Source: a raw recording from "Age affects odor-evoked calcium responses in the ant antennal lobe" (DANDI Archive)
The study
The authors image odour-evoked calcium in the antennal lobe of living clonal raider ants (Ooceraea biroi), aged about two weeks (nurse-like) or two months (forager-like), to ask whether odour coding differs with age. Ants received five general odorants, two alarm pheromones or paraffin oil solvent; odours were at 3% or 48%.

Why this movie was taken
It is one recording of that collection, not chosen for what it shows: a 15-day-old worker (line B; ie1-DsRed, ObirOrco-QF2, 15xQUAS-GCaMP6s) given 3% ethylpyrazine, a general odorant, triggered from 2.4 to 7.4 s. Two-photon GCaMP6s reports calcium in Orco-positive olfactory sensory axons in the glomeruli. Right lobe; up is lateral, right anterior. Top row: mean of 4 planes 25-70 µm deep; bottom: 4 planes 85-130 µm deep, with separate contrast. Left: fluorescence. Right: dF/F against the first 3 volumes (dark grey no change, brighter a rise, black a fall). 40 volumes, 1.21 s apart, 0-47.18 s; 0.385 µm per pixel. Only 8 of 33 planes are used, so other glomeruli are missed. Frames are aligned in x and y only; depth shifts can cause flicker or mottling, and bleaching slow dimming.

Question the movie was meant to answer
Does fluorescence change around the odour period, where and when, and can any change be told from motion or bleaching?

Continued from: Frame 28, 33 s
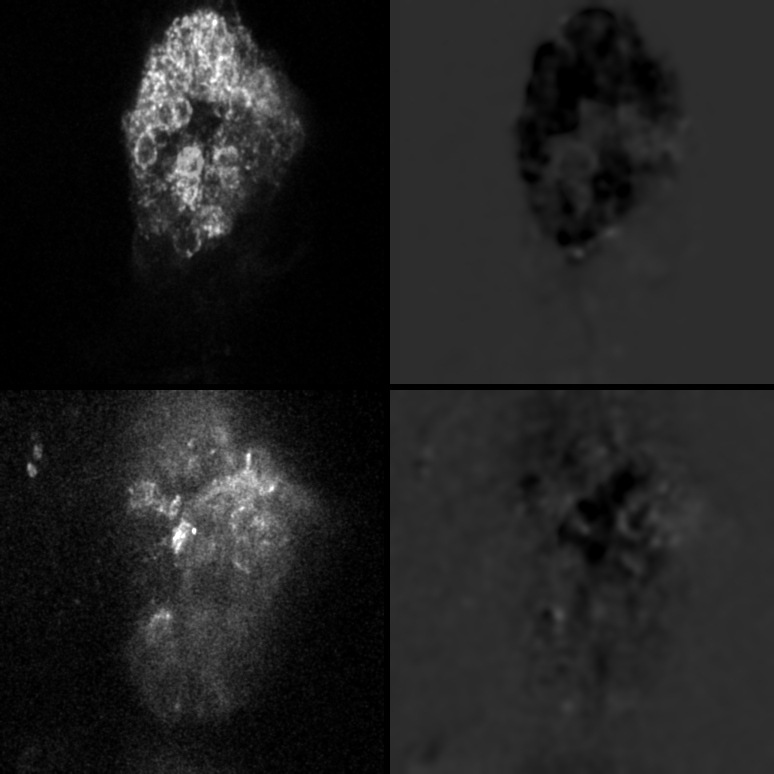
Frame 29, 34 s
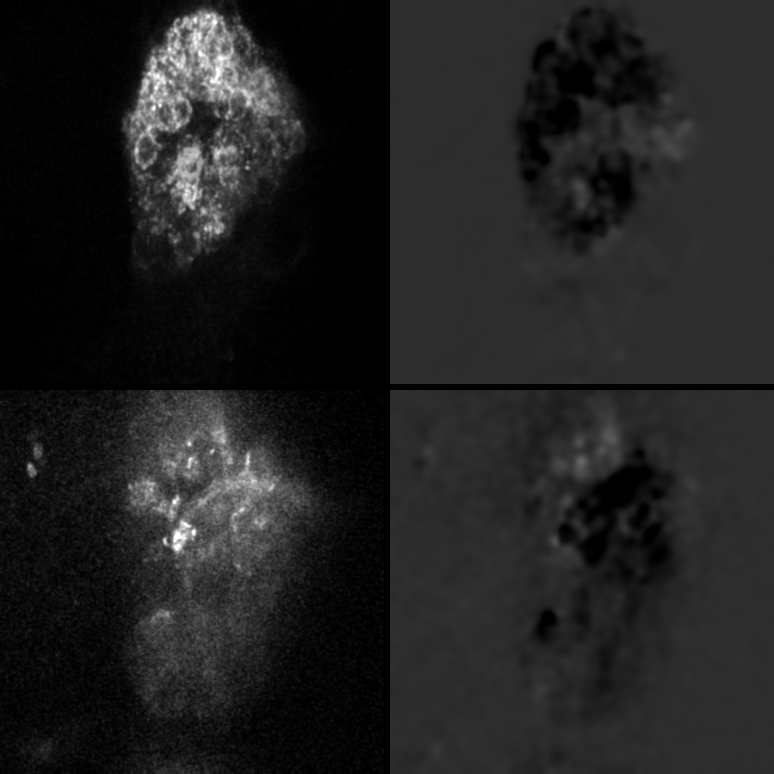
The antennal lobe probably shifts or tilts back about 26 s after the trigger ended, and its deep sensory terminals swap gains for losses within one volume. The posteromedial glomerulus, partly above baseline at 33 s, drops well below it and keeps only a faint cap. The anterior arc falls further and the curved rims beside it blur. Meanwhile, lateral glomeruli next to the arc brighten as a rounded outline and bright specks come into view.

Lateral calcium entry with inhibition of the arc could give such opposite signs. However, the lateral glomeruli also rose as the arc dimmed at 2 s, before odour could have acted, and calcium should not make new outlines appear.

In the shallow lobe, the medial tip loses its ring, a central glomerulus changes from partial ring to grainy patch, and the anterior rise returns. That again ties the anterior rise to position, so none of these changes makes a convincing late ethylpyrazine response.

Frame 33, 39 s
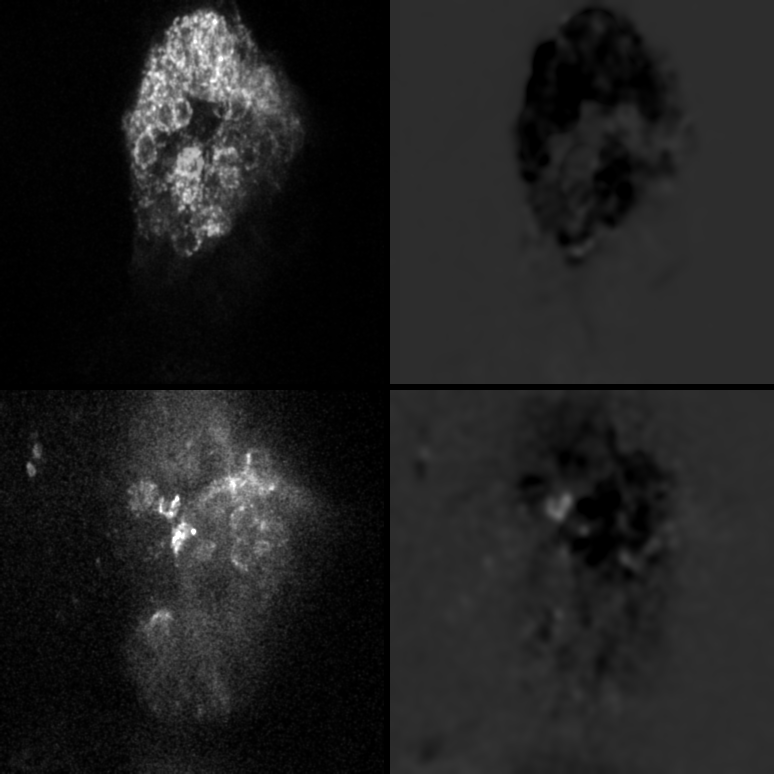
The antennal lobe probably drifts gradually in depth and then rocks abruptly again, leaving one small patch of deep terminals bright about 31 s after the trigger ended. This patch lies between the posterolateral glomerulus and the compact, very bright one. It rises from 35 s, strengthens by 38 s and stays raised at 39 s, even as the shallow medial tip rounds back into a ring. A spontaneous calcium rise is therefore possible, but the terminals also sharpen into a curved, U-shaped outline, as they would on entering focus. The rise begins far too late to be linked confidently to ethylpyrazine.

Nearby, the lateral gain of 34 s vanishes within one volume and later becomes a deficit, while rims sharpen in the deep anterior glomeruli. The posteromedial glomerulus slowly regains baseline around its cap. As the tip rounds, the posterolateral glomerulus darkens, as at 17 s, and the shallow anterior rise fades, both again favouring displacement.

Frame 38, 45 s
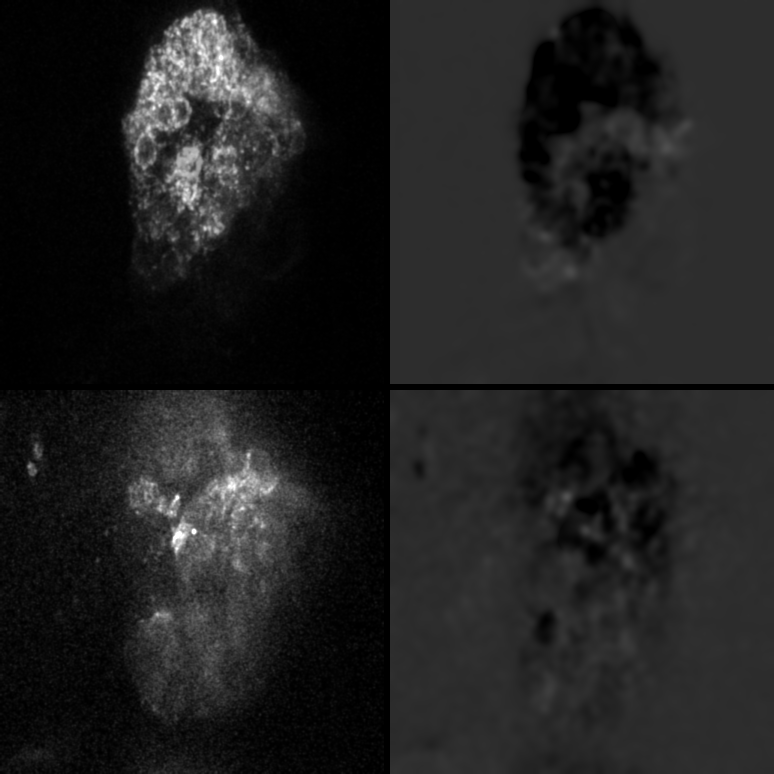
The antennal lobe probably keeps rocking and tilting, and by about 37 s after the trigger ended the small deep patch that stayed bright at 39 s has lost most of its gain. Clearing calcium could dim these terminals over a few seconds, but their U-shaped outline narrowed within one volume and now leaves mainly a single limb, while the neighbouring posterolateral glomerulus regains a rounded, grainy form. This weakens the case for the spontaneous rise I allowed at 39 s.

The posteromedial glomerulus swings below baseline at 40 s, rises slightly above it by 42 s, then falls below again with only a thin cap. Its rise came without the medial tip rounding into a ring, so one depth shift cannot explain everything; tilt fits better, although weak spontaneous calcium remains possible.

The shallow anterior rise returns as the tip lengthens. Many deep anterior terminals partly recover, which bleaching cannot do, whereas the lateral deficit persists. No odour-locked ethylpyrazine response stands out.

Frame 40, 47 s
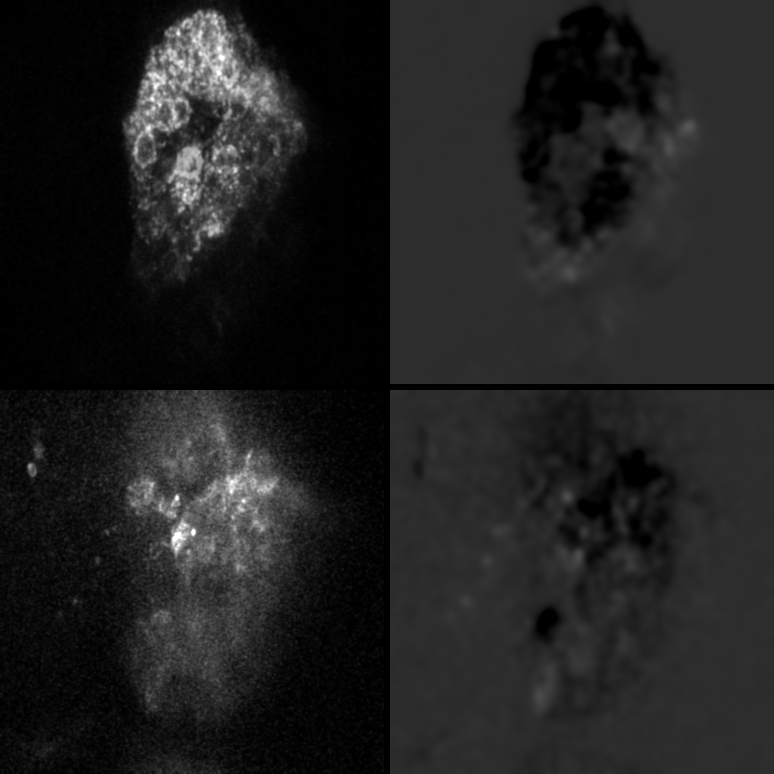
The antennal lobe probably keeps rocking and tilting to the end of the recording, almost 40 s after the trigger ended. At 46 s the shallow medial tip rounds into a ring while the deep anterior deficit spreads; one volume later the ring opens, faint processes reappear beyond it and many deep terminals partly recover. At 21 s these terminals dimmed as the tip lengthened, so tip position does not reliably predict their signal.

The posteromedial glomerulus falls to almost 30% below baseline as its bright cap gives way to a small, dim ring. Falling calcium could dim the cap, but the new outline and the return of specks posterior to the deep lobe favour displacement. The shallow lateral deficit persists at about a fifth of the starting signal, probably from drift plus bleaching.

Overall, no glomerulus here shows a response to 3% ethylpyrazine that can be told from movement. The nearest candidate is still the posteromedial glomerulus: its rise during the pulse was the largest it made, and no later swing matched it, but it brightened together with the deep anterior terminals, as it did without odour. Small responses could be masked by movement, and active glomeruli may lie in planes not shown, so this is not evidence that the ant failed to detect the odour.

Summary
In the ant antennal lobe, Orco-positive sensory axons carry odour signals into glomeruli. Spikes arriving there open calcium channels, and the calcium brightens GCaMP6s. In insects generally, axons sharing a receptor converge on one glomerulus, so an odour should raise calcium in particular whole glomeruli.

At 0 s, resting signal showed a dense lateral lobe, ring-like medial glomeruli and a few compact deep ones. Before the trigger (0-2 s), terminals already gained and lost signal as their outlines changed, probably because the lobe moved in depth. During the 2.4-7.4 s trigger, the small deep posteromedial glomerulus rose 30-47% above baseline (5-7 s), then thinned to a rim at 8 s and neared baseline by 11 s. It rose again by about 13% at 17 s and swung repeatedly afterwards without odour. Deep anterior terminals rose and fell with it, while the shallow lateral lobe sank to about 21% below baseline. A deep patch brightened at 35-39 s and mostly faded by 45 s. Rocking and tilting probably explain most changes, with bleaching adding to the lateral loss.

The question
Partly. Fluorescence does change around the odour period. The deep posteromedial glomerulus is raised from 5 to 10 s, and the deep anterior glomeruli weakly so. The posteromedial rise is the best candidate response: it is the largest that glomerulus makes here, lasts through the pulse and fades within about 4 s of its end. But it brightens together with the other deep terminals, and short processes at the deep lobe's medial margin come into view with it at 5-7 s and again at 16-17 s, long after the odour, so part of it is probably displacement. In the same ant, the matching glomerulus did not rise in a second ethylpyrazine recording, although that one may lie at a slightly different depth. In an alarm-pheromone recording it reached 35-42% well after the pulse. The response is therefore neither shown nor excluded. The shallow anterior rise at 8 s was already present at 0 and 4 s and recurred at 18, 21 and 34 s, mostly following the medial tip's position. Outlines redrawn within one volume identify movement best (8, 19, 33 and 47 s). Recovery of deep terminals argues against bleaching alone there, but the lateral decline cannot be separated into bleaching, drift and lower calcium. A response in an unshown plane remains possible.

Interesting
1. Several medial glomeruli are rings while a central neighbour looks filled (0, 19, 33 s). Sensory axons may favour the rim, as labelled honeybee sensory axons do [PMC4148592], leaving the core to unlabelled partner neurons, or a plane may simply cut a shell at different heights. The rings are clear, their cause only moderately so. Fine z-stacks with synaptic and projection-neuron labels would test this.

2. The shallow lateral lobe loses signal almost steadily from 4 to 47 s, while a central glomerulus loses only about half as much. Resting calcium could be falling in the lateral axons, but bleaching of this bright region plus drift is likelier: the lateral lobe fell 14-20% in three of five other recordings, with two different odours, and 4-5% in the other two. Confidence in a calcium change is low. Recordings without odour at several laser powers, with a calcium-insensitive axonal marker, would separate these.

3. The lobe seems to rock and tilt irregularly, before and long after odour. Muscle or haemolymph pumping could drive it. I am fairly confident of movement, but not of its source. Faster volumes with filmed mouthparts and antennae, or muscle immobilisation, could identify it.

